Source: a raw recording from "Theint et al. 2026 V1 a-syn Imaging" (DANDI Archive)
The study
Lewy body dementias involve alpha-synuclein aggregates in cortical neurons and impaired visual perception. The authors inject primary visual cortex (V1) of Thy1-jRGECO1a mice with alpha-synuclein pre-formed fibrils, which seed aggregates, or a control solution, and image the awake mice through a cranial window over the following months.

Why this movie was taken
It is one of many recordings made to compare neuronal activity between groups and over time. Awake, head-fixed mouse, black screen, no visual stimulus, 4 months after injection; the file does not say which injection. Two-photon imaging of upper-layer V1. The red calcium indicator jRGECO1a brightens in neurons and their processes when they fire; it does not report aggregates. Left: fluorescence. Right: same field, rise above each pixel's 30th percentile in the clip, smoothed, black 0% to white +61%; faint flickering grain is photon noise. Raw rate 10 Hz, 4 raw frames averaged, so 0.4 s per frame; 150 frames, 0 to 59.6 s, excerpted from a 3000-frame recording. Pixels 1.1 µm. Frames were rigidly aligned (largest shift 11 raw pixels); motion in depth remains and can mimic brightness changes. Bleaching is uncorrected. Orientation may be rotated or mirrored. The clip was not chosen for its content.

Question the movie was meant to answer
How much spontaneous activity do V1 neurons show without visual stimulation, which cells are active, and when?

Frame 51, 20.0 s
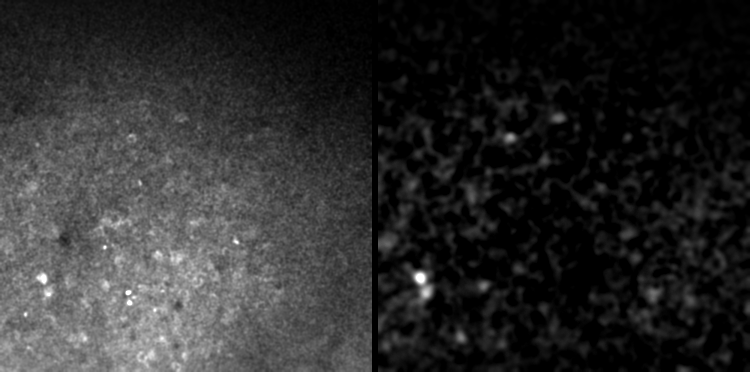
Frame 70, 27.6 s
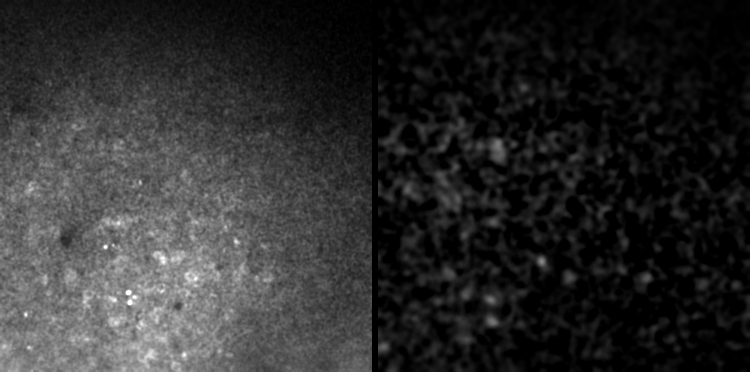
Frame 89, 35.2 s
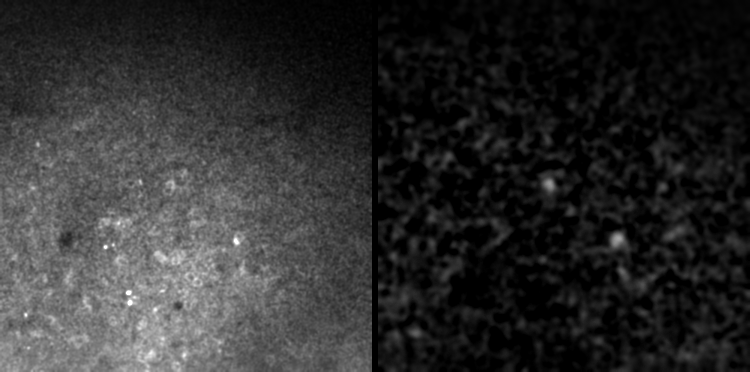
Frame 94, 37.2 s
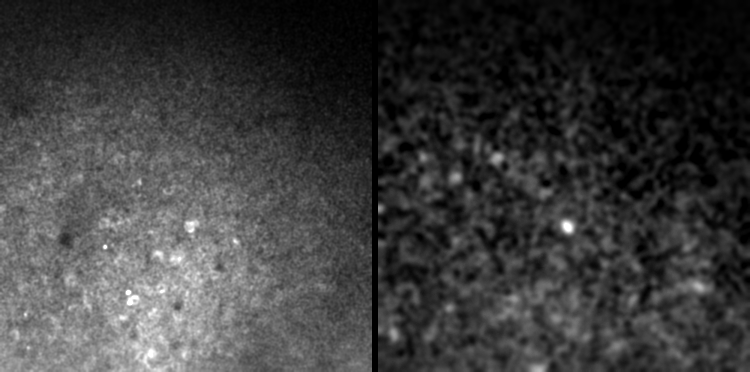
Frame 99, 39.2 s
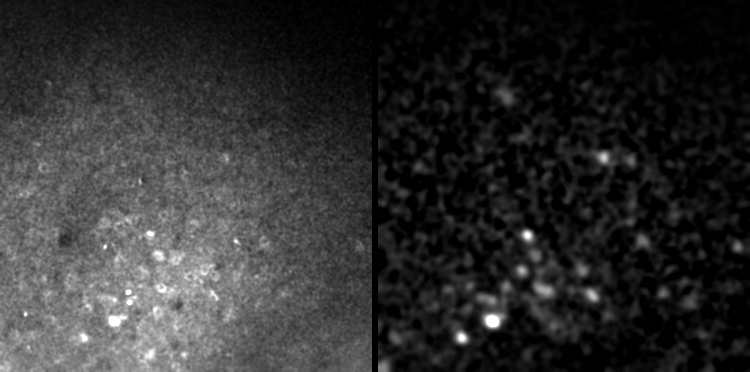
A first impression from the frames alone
The same distant pair of neurons appears to be co-activated twice, 25 s apart. Seen: the two cell bodies that stood far above the field at 13.6 s match in position the two outlying members of the staggered cluster at 38.8 s, and both are still up at 39.2 s. They are roughly 90 display pixels apart (about 150 µm if the field is near 400 µm wide), with quieter cells between them. In the sampled frames neither is strongly raised in between; one is faintly up at 20.0 s. The notes treated the two events as unrelated. Inference: a recurring ensemble, from direct or shared input, so the 37 to 39 s run may be a partial replay of a preferred group and not purely cell-specific drive. Two coincidences in one minute could still be chance.

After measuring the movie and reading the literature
Two distant brain cells repeatedly fire together
In one mouse facing a black screen, two nerve cells about 150 micrometres apart in the visual cortex lit up together twice strongly, and once more weakly, within one minute; the match is closer than time-shifted data give, but rests on only three events and its cause is untested.

Cortical neurons stay active without a visual stimulus, and some fire together. The first reader noticed two cells, 150 µm apart, lit together at 13.6 s and again near 38.8 s, and suggested a recurring ensemble.

First, what could not be done. The other 2,400 raw frames, the 10 Hz timing and any record of behaviour were unavailable, so the independent count, the firing order and the link to movement are untested.

The observation holds. The same two cell bodies brighten both times, matching within one or two pixels. The second event began at 37.6 s. A weaker joint rise lies at the start of the clip. Counting moderate events, all three of one cell's and three of the other's four are shared; each cell also rises modestly alone once.

Is it chance? The pair's correlation, 0.85, is the highest of 6,440 distant pairs, and no best pair in 2,000 time-shifted data sets exceeded 0.79. Against this, three events carry the link: the partial correlation without them is 0.30. Both strong events also fall when the whole field is bright. If events could occur only in such frames, two matches would arise 7.5% of the time and three 0.45%, before allowing for picking the pair. So coupling is likely, not settled.

Could imaging or processing have made it? Focus was normal at 13.6 s and slightly poorer only in the first frame of the second event. Removing field brightness and local neuropil leaves 0.84, and in several brighter frames both cells are silent. Averaging four raw frames can make spikes up to 0.4 s apart look simultaneous, but cannot create two events 24 s apart in the same cells. The right panel's baseline and smoothing are not responsible: the traces come from the left panel. The excerpt is one fifth of the recording and may flatter or understate the pair.

Replay of a preferred group is not supported. Of four strongly active cells at 13.6 s and fifteen at 37.6-39.2 s, only these two are shared (p=0.077), and their time courses differ within the second event.

The looser phenomenon, distant pairs sharing two or more event onsets more often than surrogates that preserve population rate, appears in four of five other movies and is absent in one; pairs sharing three or more are not in excess in any of the five. This pair could not be found in the same mouse's other movies.

Co-active pairs and recurring spontaneous ensembles in awake mouse visual cortex are published, with the same surrogate approach and longer recordings (PMC8376248). A fibril study in somatosensory cortex measured pairwise correlations (PMC8643497). The source paper could not be read and the injection group is unknown, so this says nothing about synuclein. What remains is one example of a known kind of coupling.

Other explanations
1. Chance within one minute (about 15%). For: three joint events, bright-frame null, idea and test from the same clip. Against: surrogate maximum over all far pairs.
2. Global arousal or neuropil rise alone (about 15%). For: field brightness +8.5% at f35 and +7.8% at f95, and both strong onsets lie in the brightest third of frames. Against: of the 20 brightest frames, A and B are strongly up only in the 4 belonging to the two events; at f136 (+16.7%), f94 (+11.2%), f13 (+11.0%) and f132 (+9.8%) both are below z 2; partial r 0.84.
3. Depth motion (about 3%). Against: template similarity at f35 0.720 (median 0.721), f96-99 0.70-0.71; residual shift at most 0.4 px at these frames. For: f95 is among the ten least similar frames (0.689), and one of three static puncta, beside an active cell, rose 26% at f36 and 19% at f95; the other two changed by at most 12%.
4. Different neighbouring cells at the two events (about 2%): centroids and footprints match.

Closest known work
Nearest: PMC8376248 (Pérez-Ortega, Alejandre-García, Yuste, eLife 2021; opened as passages). Same: two-photon, awake mouse visual cortex layer 2/3, spontaneous activity, co-active pairs defined against circular-shift surrogates, recurring ensembles above shuffle. Differs: GCaMP6, blue static screen, tracked up to 46 days, no synuclein model.
PMC8643497 (Brain Commun 2021; opened as passages). Same: awake mice, synuclein fibril model, pairwise correlation against circular shuffles. Differs: somatosensory cortex, striatal injection; stationary correlations unchanged, whisking-associated ones raised.
PMC4338011 (PLoS One 2015; not opened, abstract): spontaneous pairwise correlations in mouse V1, awake versus isoflurane.
Left as new: nothing beyond one example pair in this recording.

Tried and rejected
Registering both same-mouse movies by rotation (±15°), mirror and shift found no match. Looking for an ensemble beyond the pair failed. Focus change, mistaken identity and global brightening were tested and fit poorly, though brightening weakens the onset statistics. A first surrogate maximum of 0.85 equalled the real r, consistent with shuffles that left A and B mutually unshifted; repeated with that pair excluded. The first count of co-active pairs in other movies did not control population rate; redone in a check, the excess shrank but stayed in 4 of 5.

